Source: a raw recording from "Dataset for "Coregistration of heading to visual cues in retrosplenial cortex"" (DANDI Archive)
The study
The authors use two-photon calcium imaging in awake, head-fixed mice inside a round, air-floated chamber with visual cues on its wall, to ask how retrosplenial cortex relates the sense of heading to visual landmarks. Across the collection, heading relative to the wall changes by motor, by the mouse's paws, or by turning the mouse.

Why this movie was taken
It is one of many recordings, not chosen for its content. A motor turns wall and floor around female mouse SKKS112 (TITL-GCaMP6s, Slc17a7-Cre); this is from the first rotation block, lit according to the protocol. One greyscale panel shows GCaMP6s in excitatory neurons (soma recording); brightening reports calcium rises from firing. The clip covers 0 to 59.6 s in 150 frames, about 0.4 s apart, each averaging 4 raw frames (timed at 10 frames/s as in the paper; the file says about 20). Pixels are 1.63 µm, field about 780 µm. Heading starts at 359 degrees and decreases; full turns end at 17.5, 35.1 and 54.6 s. Cue positions are not recorded. Sideways motion is corrected, focus shifts and bleaching are not; smoothing is 0.7 px and contrast fixed. The picture may be rotated or mirrored.

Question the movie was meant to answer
Does the activity of individual neurons vary with heading relative to the chamber, and is any pattern repeated across turns?

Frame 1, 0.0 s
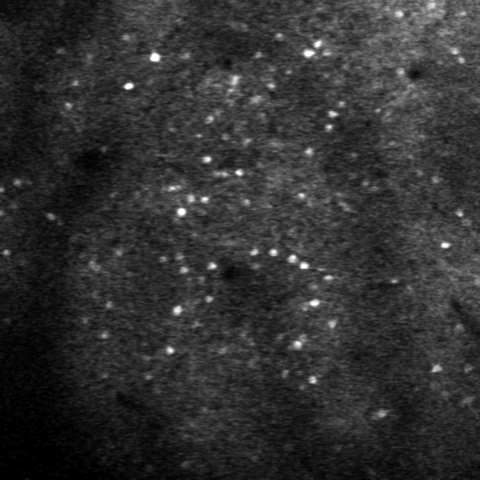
Excitatory neurons of the retrosplenial cortex, a region linking visual landmarks to the animal's sense of direction, are being filmed in an awake mouse. When one fires, calcium enters through voltage-gated channels and binds GCaMP6s, which brightens within a few hundred milliseconds and fades over a second or more, so each signal trails the spikes behind it. Because the head is fixed while a motor turns wall and floor, the vestibular organs should report no head turn. Any heading signal must therefore come mainly from vision, perhaps helped by the paws on the moving floor or by an internal estimate. A cell driven by heading or a landmark should brighten at a similar angle on each turn, whereas arousal or running need not follow that schedule.

At the start, near 359 degrees, a scattered minority of somata, each roughly 10 to 15 µm across, stand out, including several in a loose arc beside a dark patch that is probably a blood vessel's shadow. Dimmer cells sit in a hazy background of neuropil, the mesh of dendrites and axons. One frame cannot separate cells that are firing from those with high resting fluorescence or strong expression, so heading tuning cannot yet be judged.

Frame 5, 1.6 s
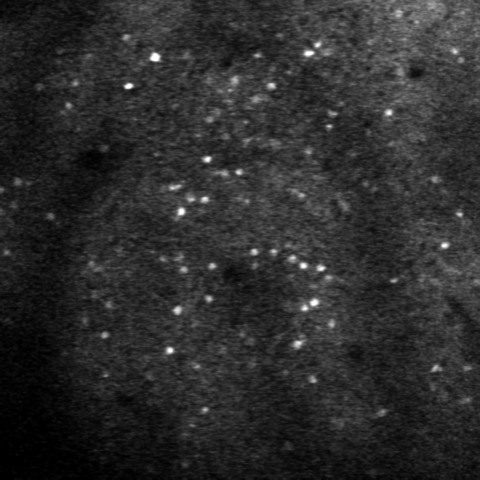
A few individual neurons probably fire at the start of this turn while their neighbours do not. A soma extending the arc beside the presumed vessel, faint at first, brightens within about 0.4 s and stays bright. Another, lone cell appears by 0.8 s, and a cell touching a bright neighbour brightens over the same period. Such a fast onset followed by a sustained signal fits calcium entering during a spike burst, then slow release from GCaMP6s or continued firing.

Three somata between the arc and the lone cell instead fade gradually over 1.6 s, probably as calcium is cleared after earlier firing. The neuropil also dims slightly, so a small focus shift could contribute to the fading, but would less easily explain isolated cells brightening beside steady ones. Several of the brightest somata barely change, which suggests high baseline fluorescence or ongoing activity.

The chamber has turned roughly 30 degrees if its speed is constant. Whether these cells prefer this heading needs the next turn, near 18 s.

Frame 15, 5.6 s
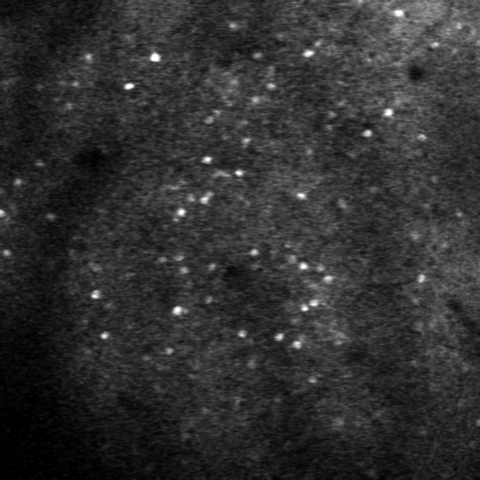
The set of active neurons is turning over, cell by cell, as the chamber moves through roughly another 80 degrees. In the arc, one soma fades within about a second and another over three, while the cell between them stays bright and the one at the arc's end brightens by 5.6 s. Two cells on the far side of the field from the arc also dim. Nearby, a soma comes on between 2.4 and 3.6 s and remains bright, as does one beside the lower end of the arc; others join only after about 4 s.

Such staggered onsets and opposite changes in close neighbours favour separate firing over a common rise in arousal or a uniform focus shift. They would suit neurons preferring different headings or views, but spontaneous sequences could look the same.

One cell brightens near 2.8 s, dims, and brightens again by 5.6 s, so a single narrow heading peak explains it poorly. Several very bright somata persist, still consistent with high baseline fluorescence or sustained firing.

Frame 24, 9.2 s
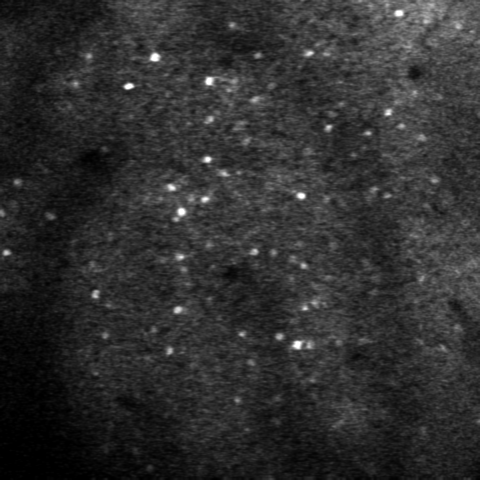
As the chamber passes the halfway point of its first turn, a new set of neurons becomes active and several earlier ones fall quiet. Around the arc, the outermost soma and a close pair dim from about 7.2 s, while a cell at its lower end brightens by 7.2 s and stays bright, joined by its immediate neighbour by 8.8 s. A soma above the vessel shadow comes on near 7.2 s and fades within about two seconds, suggesting a brief burst. Another, farther from the arc, dims over more than three seconds, probably tapering firing plus slow GCaMP6s decay.

At least three widely separated cells then brighten between 8.0 and 8.8 s and are still bright at 9.2 s. A shared preferred view, near 180 degrees, could recruit them together, but so could a movement or spontaneous event; their many unchanged neighbours argue against a global rise. Heading tuning predicts their return around 26 s, on the second turn.

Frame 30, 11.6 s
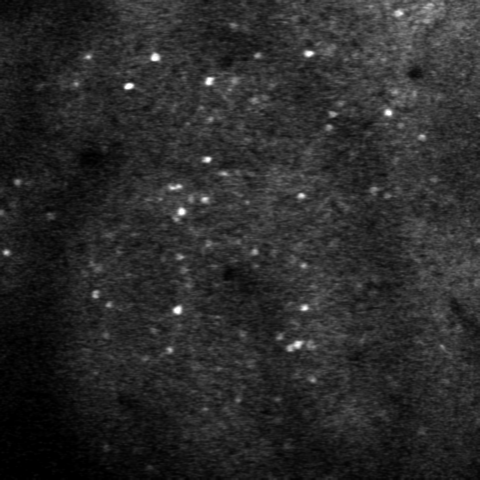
The active set keeps changing as the chamber turns roughly another 50 degrees, with new neurons coming on while nearby ones quieten. One soma brightens by about 10.4 s just as a close neighbour begins to decline. Another appears by 11.2 s against a bright soma that is itself dimming. A third emerges around 10.8 s beside a bright cell that persists. A more isolated soma strengthens sharply by 10.8 s and stays bright, probably from renewed or faster firing.

Other neurons fade over one to two seconds, consistent with calcium clearance and GCaMP6s decay once firing drops. One cell brightens by 9.6 s but is nearly gone by 10.8 s, probably a short burst.

A small focus shift could reveal cells at a neighbouring depth, but it explains these staggered onsets less well than separate firing. If heading drives them, the onsets near 10.4 to 11.2 s should recur around 28 to 29 s.

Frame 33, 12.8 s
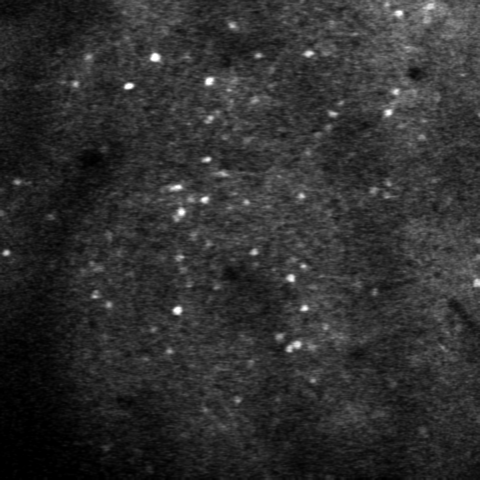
At least two neurons probably begin firing strongly in this interval, about three quarters of the way through the first turn. A soma between the central vessel shadow and a steadily bright neighbour is barely detectable at 12.4 s and bright by 12.8 s. This 0.4 s rise fits calcium entering during a spike burst. Another, near the edge of the field, is stronger by 12.8 s. Earlier, by 12.0 s, a cell next to a persistently bright soma brightens and then stays up, so the recruitment is again staggered.

A cell in the middle of the field and one of a close pair farther out instead dim gradually, consistent with calcium clearance after firing slows. Most of the brightest somata persist, which argues against a general arousal response, though it does not exclude local spontaneous activity.

The chamber turns only about 25 degrees here. If heading or a landmark recruits these cells, they should return near 29.5 to 30.5 s.

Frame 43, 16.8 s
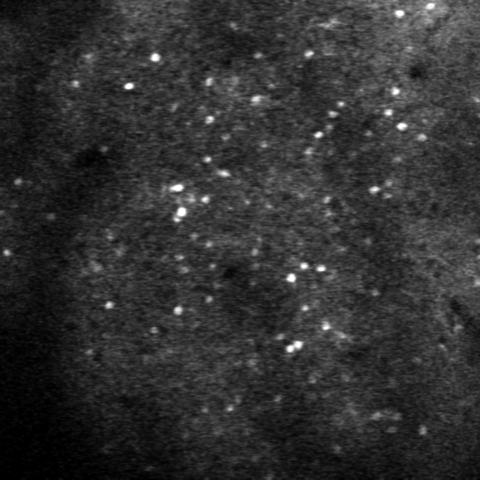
A new group of neurons becomes active in the last quarter of the first turn. Next to a soma that stays bright beyond the central vessel shadow, one neighbour strengthens from 13.6 s and a second, undetectable at 14.0 s, is bright by 14.8 s. A third, toward the close pair, builds up more gradually. All remain bright at 16.8 s, probably through continued firing. A soma higher in the field is instead bright at about 13.6 to 14.4 s and then fades, as a short burst would.

Two of the brightest somata dim from about 14.8 s, so their earlier brightness was probably at least partly firing. A focus shift could contribute to these near-simultaneous changes.

As heading nears its starting value, the arc seen at 0 s comes back only in part. The two neighbours just described belong to it, but only one of them was bright at 0 s, and three more of its somata that were bright then stay dim or undetectable through 16.8 s. Cells in a line near the small round vessel shadow strengthen as well, yet at least one of these was silent at 0 s. The active set is therefore not simply returning with heading. The group beside the central shadow should recur near 32 s if heading drives it.

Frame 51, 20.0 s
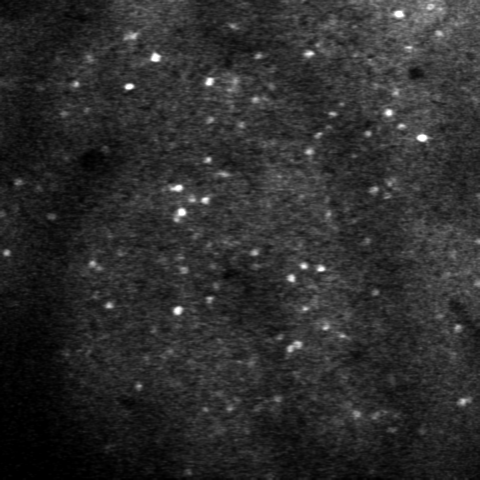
The neuronal ensemble changes again as the first turn ends and the second begins, over about 65 degrees of chamber rotation. In the loose cluster beside the small round vessel shadow, one soma brightens sharply between 16.8 and 17.2 s and stays bright, suggesting a burst followed by sustained firing. One clustermate fades within about a second and another over roughly two, while a third stays bright. These opposite changes favour separate firing over a shared focus shift. Most of the nearby line of somata also dims, but its lower end persists.

A cell between the cluster and that line strengthens by 18.8 to 19.6 s, and others, widely separated, are brighter by 19.6 s. The close pair beyond the central vessel shadow declines, probably as firing slows and calcium clears.

An early onset and unequal fading also occurred near the start of the first turn, but a partial resemblance is not yet repeated heading tuning; the same cells must return at matching angles.

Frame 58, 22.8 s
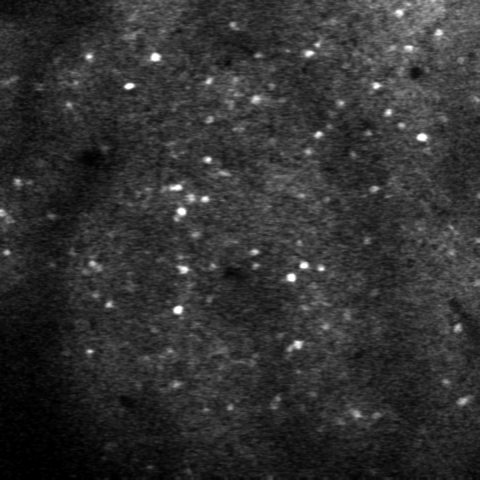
Over roughly another 57 degrees of the second turn, new neurons join the active set one after another while others go quiet. Between 20.8 and 21.6 s two well-separated somata brighten: one beyond the line near the small round vessel shadow, the other on the near side of the central vessel shadow. Both stay bright, so firing probably continues after the first burst. Two more, toward the opposite edge of the field, are up by about 22 s, and another near the small round shadow rises only between 22.0 and 22.8 s.

Within the line, one soma strengthens as its lower neighbour fades. In the close pair beyond the central shadow, one cell dims while its partner stays bright. A focus shift would hardly separate such close neighbours.

These headings correspond to about 2.5 to 5.3 s on the first turn, which allows a first test of single cells, with mixed results. The soma by the central shadow was steady or falling then, so its onset does not repeat. A dim soma high toward the field edge does repeat: it was lit only briefly near 2.0 to 3.6 s and lights briefly again near 21.2 s, both about 80 degrees into the turn. Two matching visits are suggestive of heading tuning, no more.

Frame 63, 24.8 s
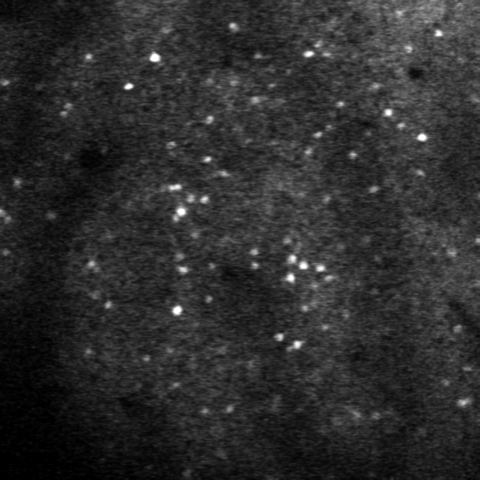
At least two excitatory neurons probably begin firing near the end of this interval, as the chamber turns about 40 degrees toward the halfway point of its second turn. In the cluster beside the central vessel shadow, a soma barely detectable at 24.0 s appears by 24.4 s and is brighter at 24.8 s, while three immediate neighbours stay bright. A fainter clustermate joins by 24.8 s. Farther from the shadow, a cell next to a steady soma follows the same rapid course, fitting calcium entry during nearly synchronous bursts. A lone cell had already risen by 24.0 s.

Several neurons near the small round shadow instead fade, one largely by 24.0 s, as calcium clears after firing.

The late onsets match about 7 s on the first turn, but the cluster soma did not brighten then. It belongs to the arc, was bright at 0 s and was simply fading through 7 s. Its bright neighbours include the two cells that came on near 14 to 15 s and have been lit ever since, nearly half a turn later. Neither pattern fits a single, narrow preferred heading.

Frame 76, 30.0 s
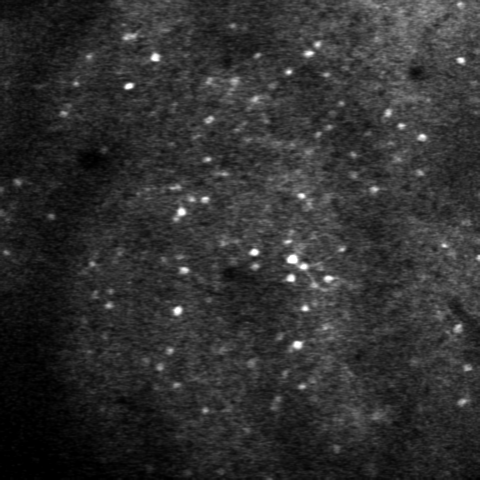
Active neurons continue to change one by one as the chamber turns roughly another 107 degrees on its second turn. A soma bordering the central vessel shadow, moderately bright until 26.4 s, jumps by 26.8 s and stays up, probably a burst followed by continued firing. It lies about 70 µm from the soma that came on near 12.8 s. That other cell has been bright without a break since then, for about 17 s and almost a full turn, so its brightness at the predicted heading near 30 s is no evidence of heading tuning.

In the neighbouring cluster, one cell fades out by 30.0 s, another brightens, dims and rises again, and one below comes on by 28.4 s. In the close pair, one cell dims and recovers while its partner declines. Several distant cells join at 28.4 to 29.2 s, matching the headings of some first-turn onsets, though their identity is uncertain.

By 30.0 s thin branches show within the cluster, probably dendrites or axons loaded with calcium during strong activity; a slight focus shift could also expose them.

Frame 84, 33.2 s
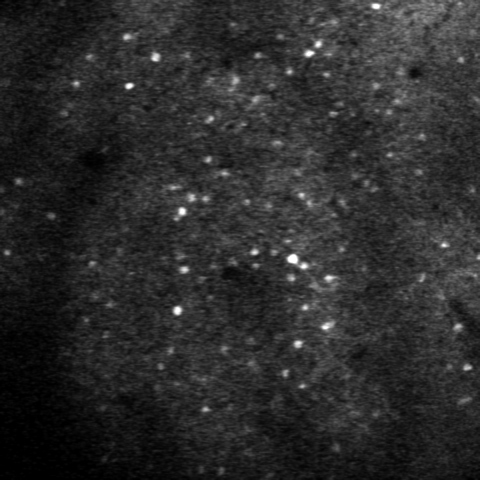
Activity in the cluster beside the central vessel shadow wanes while at least two neurons elsewhere become active, over roughly another 65 degrees of the second turn. One clustermate dims by 31.6 s, the soma nearest the shadow fades more slowly, and the fine branches are largely lost by 32.8 s, probably as firing slows and calcium clears. The brightest cluster soma persists. The line near the small round shadow also fades over one to two seconds.

Below the cluster, a soma builds gradually from about 31 s and is bright by 32.8 to 33.2 s, fitting mounting spike activity. A distant one at the field edge appears by 32.0 s and stays up. A small focus shift could contribute to the fading, but these opposite changes favour separate firing.

The group that came on near 14 to 15 s was predicted to recur around 32 s, and it does not. One of its two cluster members stays dim through 33.2 s and the other has never gone dark, which argues against a single, fixed heading preference for those cells. A smaller soma above the central shadow does better: it came on near 12.4 s on the first turn, was quiet from about 20 to 31 s, and is up again by 32.8 s, about 50 degrees later in the turn.

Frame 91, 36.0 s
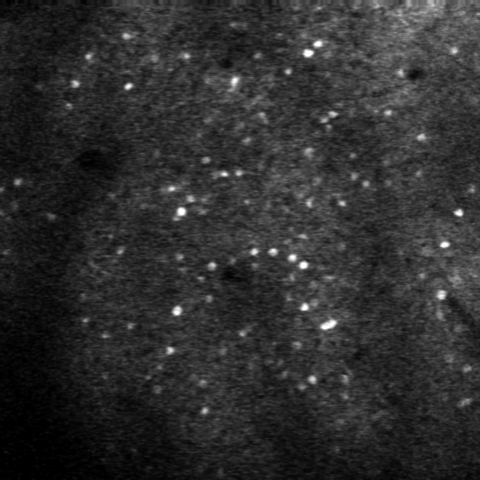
Different neurons become bright as the second turn ends and the third begins, over roughly 50 degrees, but the brain also moves. From about 33.6 s it sits displaced, and the texture between the somata changes at the same moment, so focus has probably shifted. Several changes begin there together: a cell below the central row dims sharply, a touching pair intensifies, and one of the steadiest somata in the field loses much of its signal. In head-fixed mice, axial shifts of a few micrometres accompany movement and alter fluorescence without any firing [PMC7318612], so this group of changes cannot be credited to neurons alone.

Firing explains other changes better. The brightest soma of the row beside the central shadow declines gradually only after about 35 s while its immediate neighbour stays bright, and a soma beside the elongated vessel shadow builds through 35.6 s.

Between 35.6 and 36.0 s, two somata continuing this row brighten further, as near-synchronous bursts would. The row is the arc seen at 0 s. Its return near the starting heading is not a clean repeat, since one of these two somata and their neighbour were nearly silent at the same heading at 17.5 s and the brain is now displaced.

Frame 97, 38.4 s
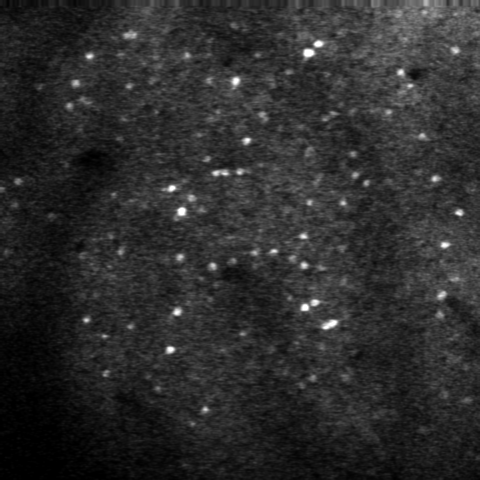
Brightness is passing from the row beside the central vessel shadow to other excitatory neurons as the third turn covers roughly 40 degrees. The row's members fall unevenly. One of the two that rose together at 36.0 s and another farther along weaken by about 37.2 s, while the second of the pair holds until 38.0 s and the end cell dims by 38.4 s. Unequal declines suggest that firing stopped at different times, but the brain stays displaced, and its displacement grows during these seconds, so focus may contribute.

At 36.8 to 37.2 s several well-separated somata beyond the row brighten sharply together and then hold or fade slowly. Synchronous bursts would look like this, and so would a small step in depth. Two more cells build gradually, one above the row and one touching a steadily bright soma below it.

One distant soma that jumps at 36.8 to 37.2 s also jumped at 19.2 s, at nearly the same heading, 30 to 40 degrees into the turn. It was silent there on the first turn and also rose near 29.2 s. If heading drives it, it should rise again around 56 to 57 s. The row, by contrast, brightened near the start of turns one and three but only in part near the start of turn two.

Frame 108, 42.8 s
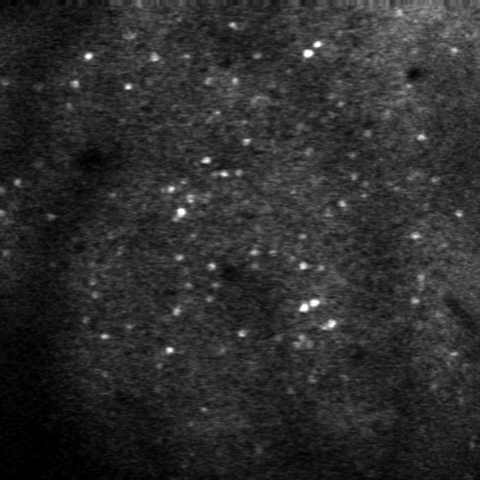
Several neurons become active one after another while others fall quiet, as the chamber turns roughly another 80 degrees of its third turn. A soma toward the field edge beyond the elongated vessel shadow loses most of its signal between 39.2 and 40.0 s, while another nearby appears faintly at about 40.8 s and is bright by 42.8 s. Two somata beside that shadow also fade as two others emerge. The brain is still displaced for most of these seconds, so a focus change could help explain this exchange.

Separate firing explains other changes better. In the pair just below the row, one cell intensifies by 40.0 s beside a steady partner, while in the touching pair below, one dims and the other persists. Farther off, an isolated soma strengthens by 41.2 s and stays bright, probably firing repeatedly.

The best sign of heading tuning so far comes from a dim soma near the field edge, beside the dark patch farthest from the row. It lights up near 41 s, as it did near 5 s and, more weakly, near 23.5 s, each time about 100 to 130 degrees into the turn, and it is quiet in between. One such cell among hundreds could still be coincidence.

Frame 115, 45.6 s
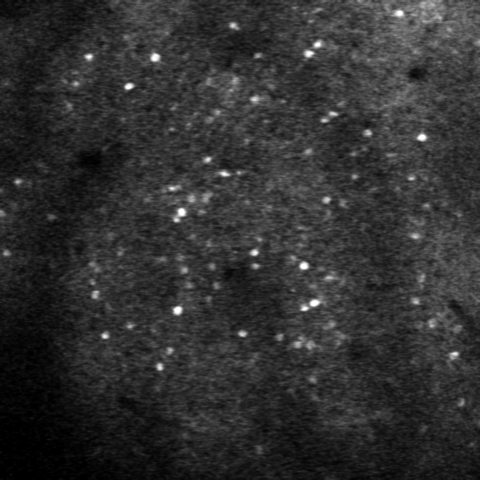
Most of the brightness changes here come at one moment, when the displaced brain moves back, so they probably reflect focus more than firing. The chamber meanwhile passes halfway through its third turn, covering about 55 degrees. Between 43.2 and 43.6 s the texture between the somata changes more abruptly than anywhere else in the movie. At that step the remaining member of the touching pair drops by more than half, one cell of the pair below the row weakens, and several others jump up: a soma bordering the central vessel shadow, one across the shadow from the pair, and one of the field's brightest somata, which had been dim for about 10 s.

GCaMP6s can lose half its signal in about 0.65 s in transgenic mice [PMC4177405], so no single drop is impossibly fast. It is the coincidence of losses, gains and movement that points to depth.

Some changes lie outside the step. A soma above the pair dims by 44.0 s and is bright again by 45.6 s, probably through renewed firing, and two adjacent somata farther off appear only at the end.

Onsets also occurred near halfway on turns one and two, but changes tied to a movement are weak evidence for heading tuning.

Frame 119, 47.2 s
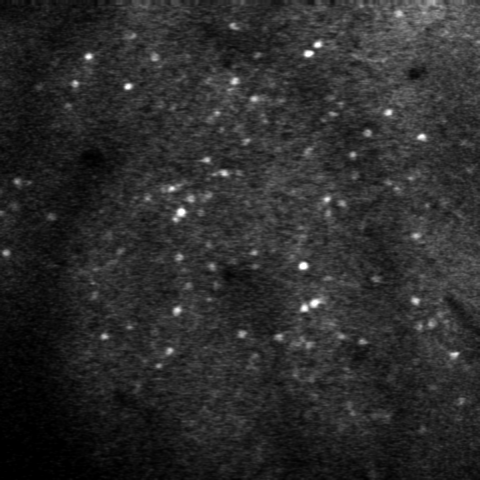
Several excitatory neurons dim while others brighten as the chamber turns roughly another 30 degrees just past the middle of its third turn, and renewed brain displacement from about 46.0 s accounts for part of this. A soma bordering the central vessel shadow, bright at 45.6 s, dims to a faint spot, and an isolated one far across the field does the same. Both had brightened when the brain moved back at 43.6 s, so they are probably leaving the focal plane again, though slowing spikes could add to the fall. In two touching somata near the small round shadow, one fades first and its partner follows by 47.2 s.

The pair below the row and one of its neighbours stay bright, so the whole field is not simply blurred; cells at slightly different depths would be affected differently.

A few cells build up gradually from about 46.4 s. Near the small round shadow, one soma undetectable at 46.8 s is bright at 47.2 s and another strengthens, as bursts would, but these too come while the brain is displaced and need to persist.

Their heading matches about 10.8 and 28.4 s, when other onsets occurred. Without matched cells, that says little about tuning.

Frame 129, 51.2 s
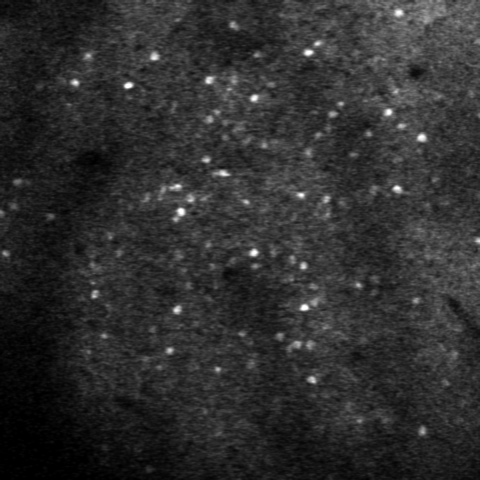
Neurons around the central vessel shadow change brightness again as the chamber turns roughly another 74 degrees of its third turn, partly because the displaced brain settles back near 49.6 s. A soma bordering the shadow, weak until 49.2 s, is strong by 50.4 s and still bright at 51.2 s. This cell has now brightened each time the brain came back and dimmed when it was displaced, so its rise is more likely a return to focus than heading-linked firing. It is also not the soma that came on near 12.8 s, which lies about 70 µm away and is still dim.

Other changes fit firing better. A long-bright neighbour declines from about 50.0 s. In the pair below the row, one cell fades over two seconds and its partner stays bright. Farther off, one soma appears by 49.2 s and another builds through 50.4 s; one below the pair is bright only at 51.2 s. Near the small round shadow, two somata are still bright, one after a dip near 48 s.

The smaller soma above the central shadow, active late in turns one and two, is bright again from about 50.4 s. Its activity now falls late in all three turns, which modestly supports heading tuning in that one cell.

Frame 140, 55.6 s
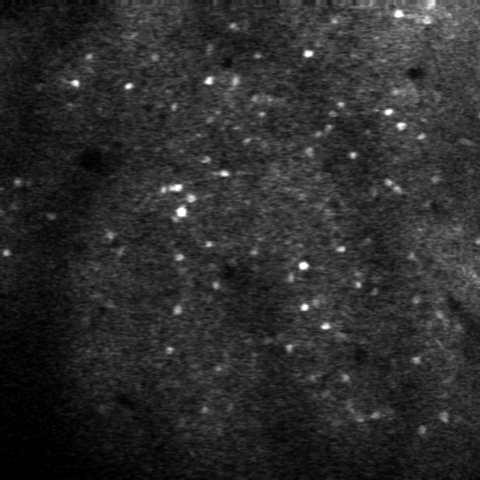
Different excitatory neurons become bright as the third turn ends and the fourth begins, over roughly 75 degrees, though tissue movement complicates the handover. Close to the central vessel shadow, the soma that first came on at 12.8 s reappears between 51.2 and 52.0 s, about 40 degrees later in the turn than before. On the second turn it had simply stayed bright from the first until about 32 s, so this is not a clean repeat. At 53.2 s it loses more than half its signal, together with the soma bordering the shadow and a more distant cell, just as another soma appears. The brain is displaced again at that moment and the texture between somata changes, so the shared step is probably a focus change.

Separate firing better explains the changes outside that step. Two somata farther off have dimmed by 52.0 and 52.8 s. After the step, a cell near the central shadow keeps building to 54.8 s and stays bright, as does one below it, and the brightest member of a compact cluster strengthens through 55.6 s.

Some onsets therefore straddle the return to the starting heading, as before, but this remains weak support for tuning. The recurrence predicted near 56 s is not yet testable.

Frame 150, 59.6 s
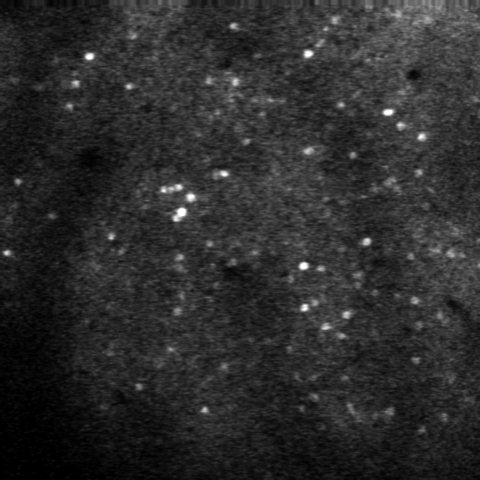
Neurons trade activity again as the fourth turn covers roughly another 70 degrees, with the brain displaced for nearly all of it. Beyond the central vessel shadow, a soma bright at 55.6 s declines over the next two to three seconds, while a cell about 40 µm away emerges by 56.4 s and stays bright. In the row beside that shadow, an end cell is active from about 56.8 s and fading by 59.6 s, while one above it builds through 58.4 s, probably through mounting firing. A distant soma brightens sharply between 58.8 and 59.6 s, as in a burst.

In the line near the small round shadow, the lower-end cell strengthens by 56.4 s and persists as its middle neighbour dims. The lower-end cell was also bright from about 17 to 30 s and from about 43 to 53 s, across most headings, so it does not support tuning.

The recurrence predicted near 56 s is met by one distant soma, which rises between 56.4 and 57.6 s after rising near 19.2 and 37 s, all about 30 to 50 degrees into a turn. It was silent there on the first turn and also rose near 29.2 s, so the match is partial. Over three full turns individual activity clearly varies, and a few cells return at matching headings, but most do not.

